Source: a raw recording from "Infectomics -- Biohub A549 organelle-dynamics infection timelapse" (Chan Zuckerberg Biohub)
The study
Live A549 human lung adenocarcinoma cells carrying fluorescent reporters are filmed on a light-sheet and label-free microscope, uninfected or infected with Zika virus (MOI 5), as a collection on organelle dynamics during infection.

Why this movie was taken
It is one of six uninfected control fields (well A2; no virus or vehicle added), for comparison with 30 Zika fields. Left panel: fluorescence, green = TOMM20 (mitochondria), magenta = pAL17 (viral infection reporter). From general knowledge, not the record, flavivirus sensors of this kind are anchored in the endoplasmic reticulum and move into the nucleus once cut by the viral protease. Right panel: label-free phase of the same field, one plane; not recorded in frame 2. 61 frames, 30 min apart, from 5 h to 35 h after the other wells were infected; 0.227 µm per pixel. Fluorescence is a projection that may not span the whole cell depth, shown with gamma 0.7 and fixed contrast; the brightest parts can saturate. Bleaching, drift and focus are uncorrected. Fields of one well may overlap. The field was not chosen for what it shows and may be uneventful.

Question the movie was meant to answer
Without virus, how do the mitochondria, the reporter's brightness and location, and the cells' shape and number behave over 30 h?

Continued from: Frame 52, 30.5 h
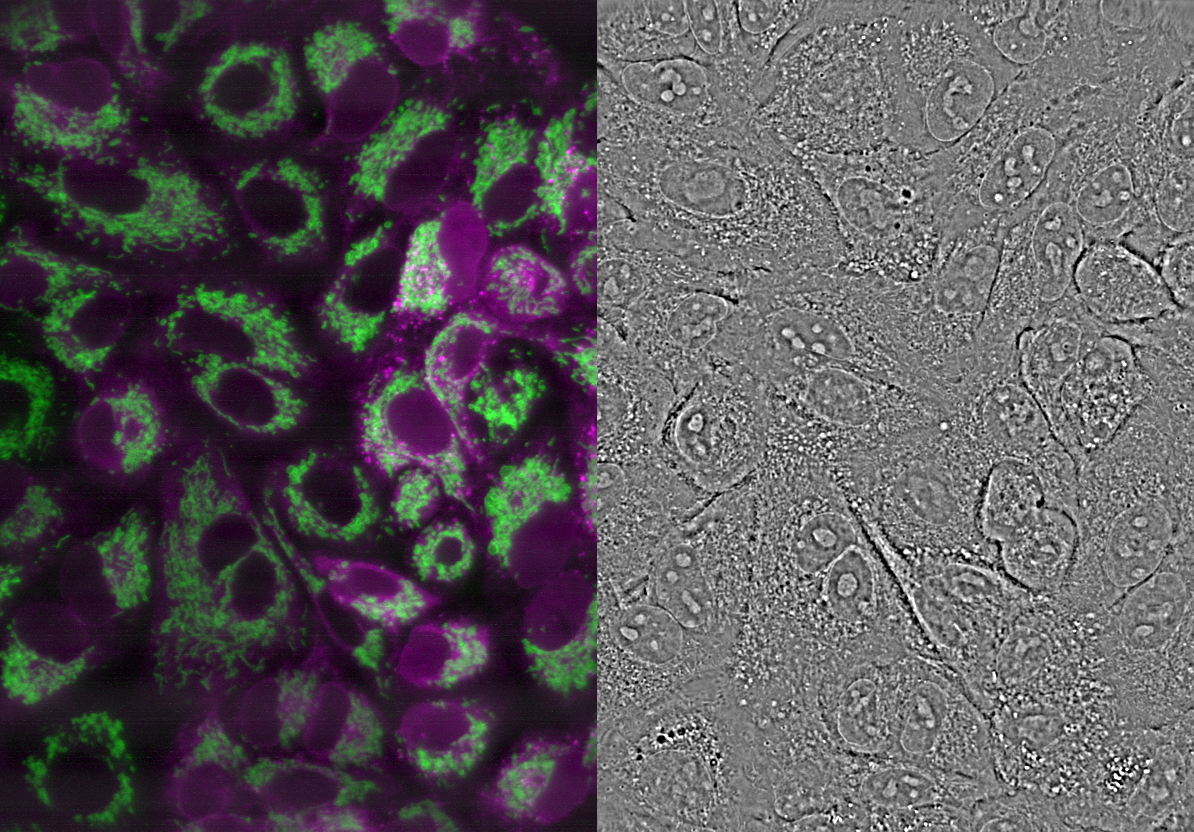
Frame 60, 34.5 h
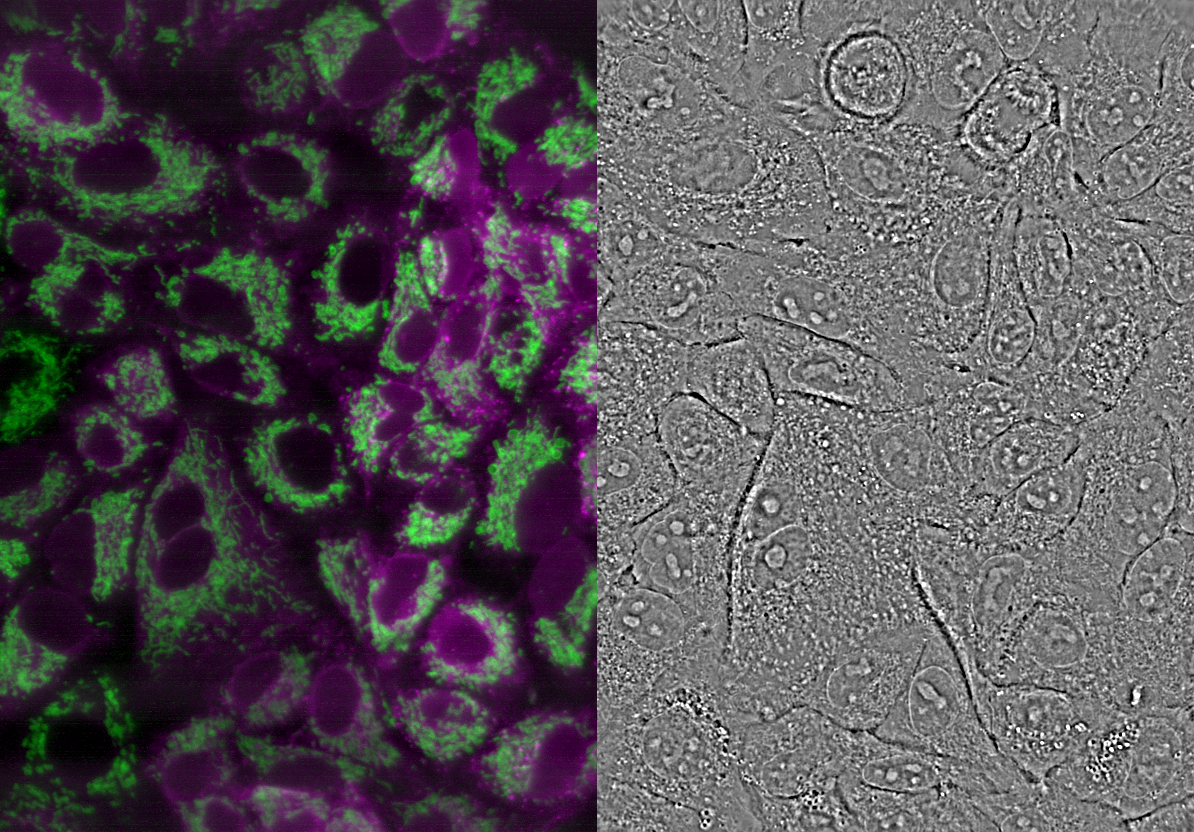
The control sheet keeps proliferating despite crowding. The ring-mitochondria cell right of centre is flat at 31.0 h, two small round daughters by 32.0 h, and re-spreading with nuclei by 34.5 h. The compact cell above and left of the paired nuclei is round by 33.0 h and two cells by 34.0 h. Cells cut by the frame contract at the right edge (32.0 h) and the bottom edge (32.5 h), probably also in mitosis. Near the top, one cell is contracted at 34.0 h and cleaving at 34.5 h, while its spread neighbour has rounded, probably into mitosis.

The cell with the pAL17-bright nucleus also divides. At 33.0 h TOMM20 and pAL17 puncta ring a darker centre, and by 34.0 to 34.5 h two daughters again show nuclear pAL17. This return suggests some reporter can enter nuclei without virus, weakening my preference for squeezing, although both nuclei are narrow too.

The clumped-TOMM20 cell now has finer mitochondria surrounding a nucleus, so its network is partly recovering, arguing against irreversible damage. The paired nuclei still share one mitochondrial surround, now stretched into a triangle.

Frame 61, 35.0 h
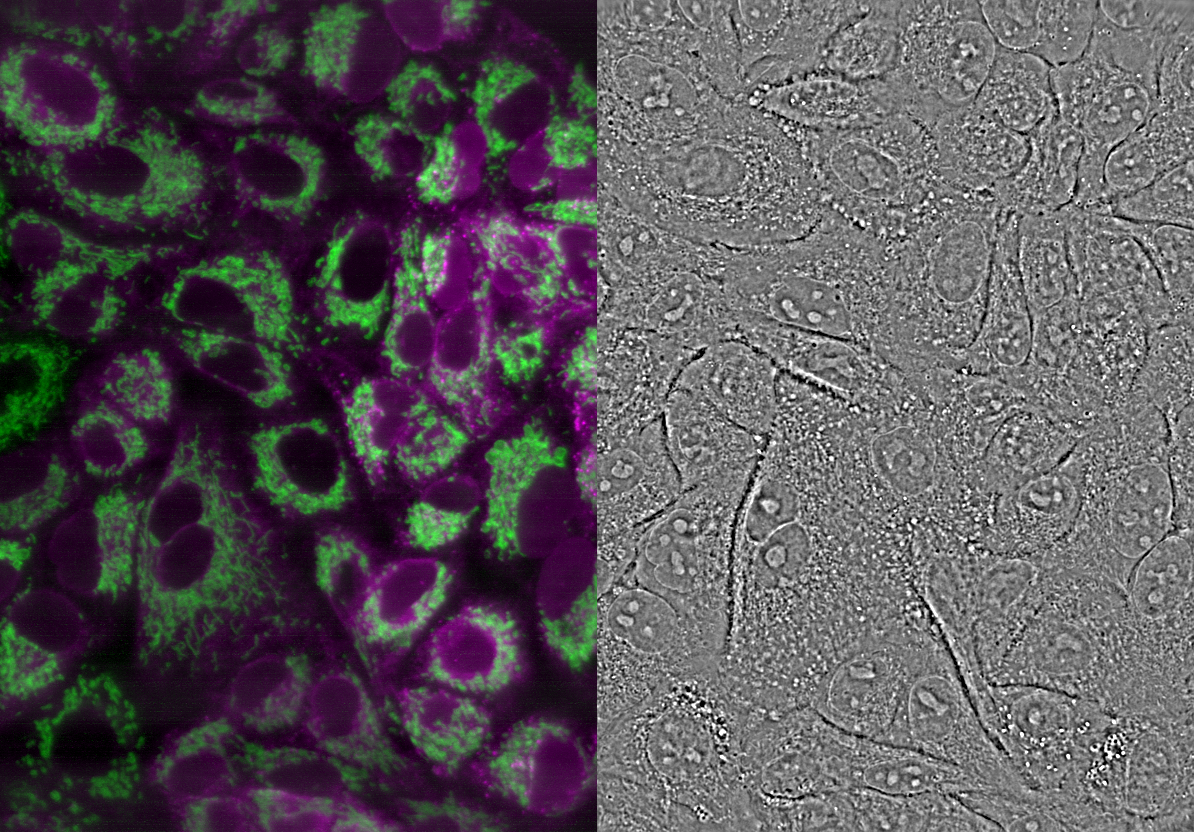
The control sheet is still dividing at the last time point. Near the top, the cell that was round at 34.5 h is now two TOMM20-bearing cells, one already drawn out into a spindle, confirming mitosis. The cleaving cell beside it has become two daughters with re-formed nuclei, their mitochondria gathered beside or partly around them, so nuclear reassembly and respreading again fit within about half an hour.

The paired nuclei remain together while their shared mitochondria spread as long threads into the lower cytoplasm, probably along microtubules; this cell has stayed binucleate for 30 h. Elsewhere some mitochondria appear as hollow TOMM20 rings, probably swollen or looped organelles, at both times, so such shapes need no virus.

The narrow daughters keep nuclear pAL17 after respreading, at about 0.8 and 1.3 times the surrounding cytoplasm, while in most other sampled cells the nucleus carries only 0.2 to 0.65 of it. Without virus, pAL17 therefore still varies with division, cell shape and from cell to cell, and nuclear brightness alone is a poor infection call.

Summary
These uninfected A549 cells turn a patchy layer into a crowded sheet by crawling, spreading and dividing. At 5 h bare ground fills roughly a quarter of the field. From 7 h to 35 h there are about twenty-two divisions, plus up to six probable ones at the frame edges. Cells contract or round, cleave and respread, often within an hour. Gaps shrink to under a tenth of the field by 14.5 h and are nearly gone by 20 h, yet division continues to the end.

Mitochondria follow this cycle. TOMM20 shows threads and rings around interphase nuclei, short pieces in mitotic cells, and one-sided caps in many new daughters (11 to 13 h) that often later spread into rings. Microtubule transport and mitotic fission probably drive this, but neither was labelled.

pAL17 stays mainly cytoplasmic with a weaker nuclear signal. In mitosis it clumps around or overlies the chromosome region, as ER would once the nuclear envelope breaks down. One probable dying cell or remnant, present from 5 h, shows reporter signal at 6.5 to 7 h; I saw no widespread death.

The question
The movie answers partly. Cell number and shape are clear: visible cells roughly double (5 versus 35 h), although migration across the field edges prevents an exact growth rate. Mitochondria stay abundant, and their arrangement changes with division and spreading without sheet-wide collapse or fragmentation (11, 15.5, 22.5, 35 h).

pAL17 location is answered fairly well: it is mostly cytoplasmic, with mitotic overlap (9.5, 15.5 h) and occasional bright nuclei (25 to 27, 34 to 35 h). Brightness clearly falls, but not why. Division is not needed: in the binucleate cell, which never divides, perinuclear pAL17 drops about fourfold and TOMM20 about 2.5-fold, and an undivided upper-left cell loses most of its pAL17 by 16.5 h and then holds steady. Bleaching, reporter turnover, spreading and focus remain possible. A drop in brightness is therefore no sign of infection by itself. Fields of one well cannot show how Zika differs.

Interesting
1. The probable binucleate cell keeps paired nuclei for 30 h and never divides; by 35 h its mitochondria form long threads. It could be a tetraploid cell arrested through p53 after failed cytokinesis, or a fused pair. But the mononucleate upper-left cell also goes 30 h undivided, and primary fibroblasts made binucleate with little manipulation can keep cycling (PMC554097). Persistence is clear, a single cytoplasm is likely, arrest is a weak guess. Test with a membrane label, DNA content, p21 staining and p53 knockdown.

2. Bright nuclear pAL17 appears in one narrow cell, dims little more than the whole sheet does, then recurs in both daughters (25 to 35 h). Uncut reporter may enter nuclei, leak there at mitosis, or merely look brighter in squeezed nuclei. Recurrence is fairly sure, the cause is not. Test with 3D imaging, a cleavage-resistant pAL17, and an ER marker to scale nuclear signal, as done for a dengue reporter (PMC9640912).

3. One cell has clumped TOMM20 well before 18 h, coarsest from about 19.5 to 30 h, yet survives and shows finer mitochondria by 33 to 35 h. This suggests reversible stress, with moderate confidence because crowding complicates tracking. Test with membrane-potential dye, a DRP1 inhibitor and a caspase reporter.

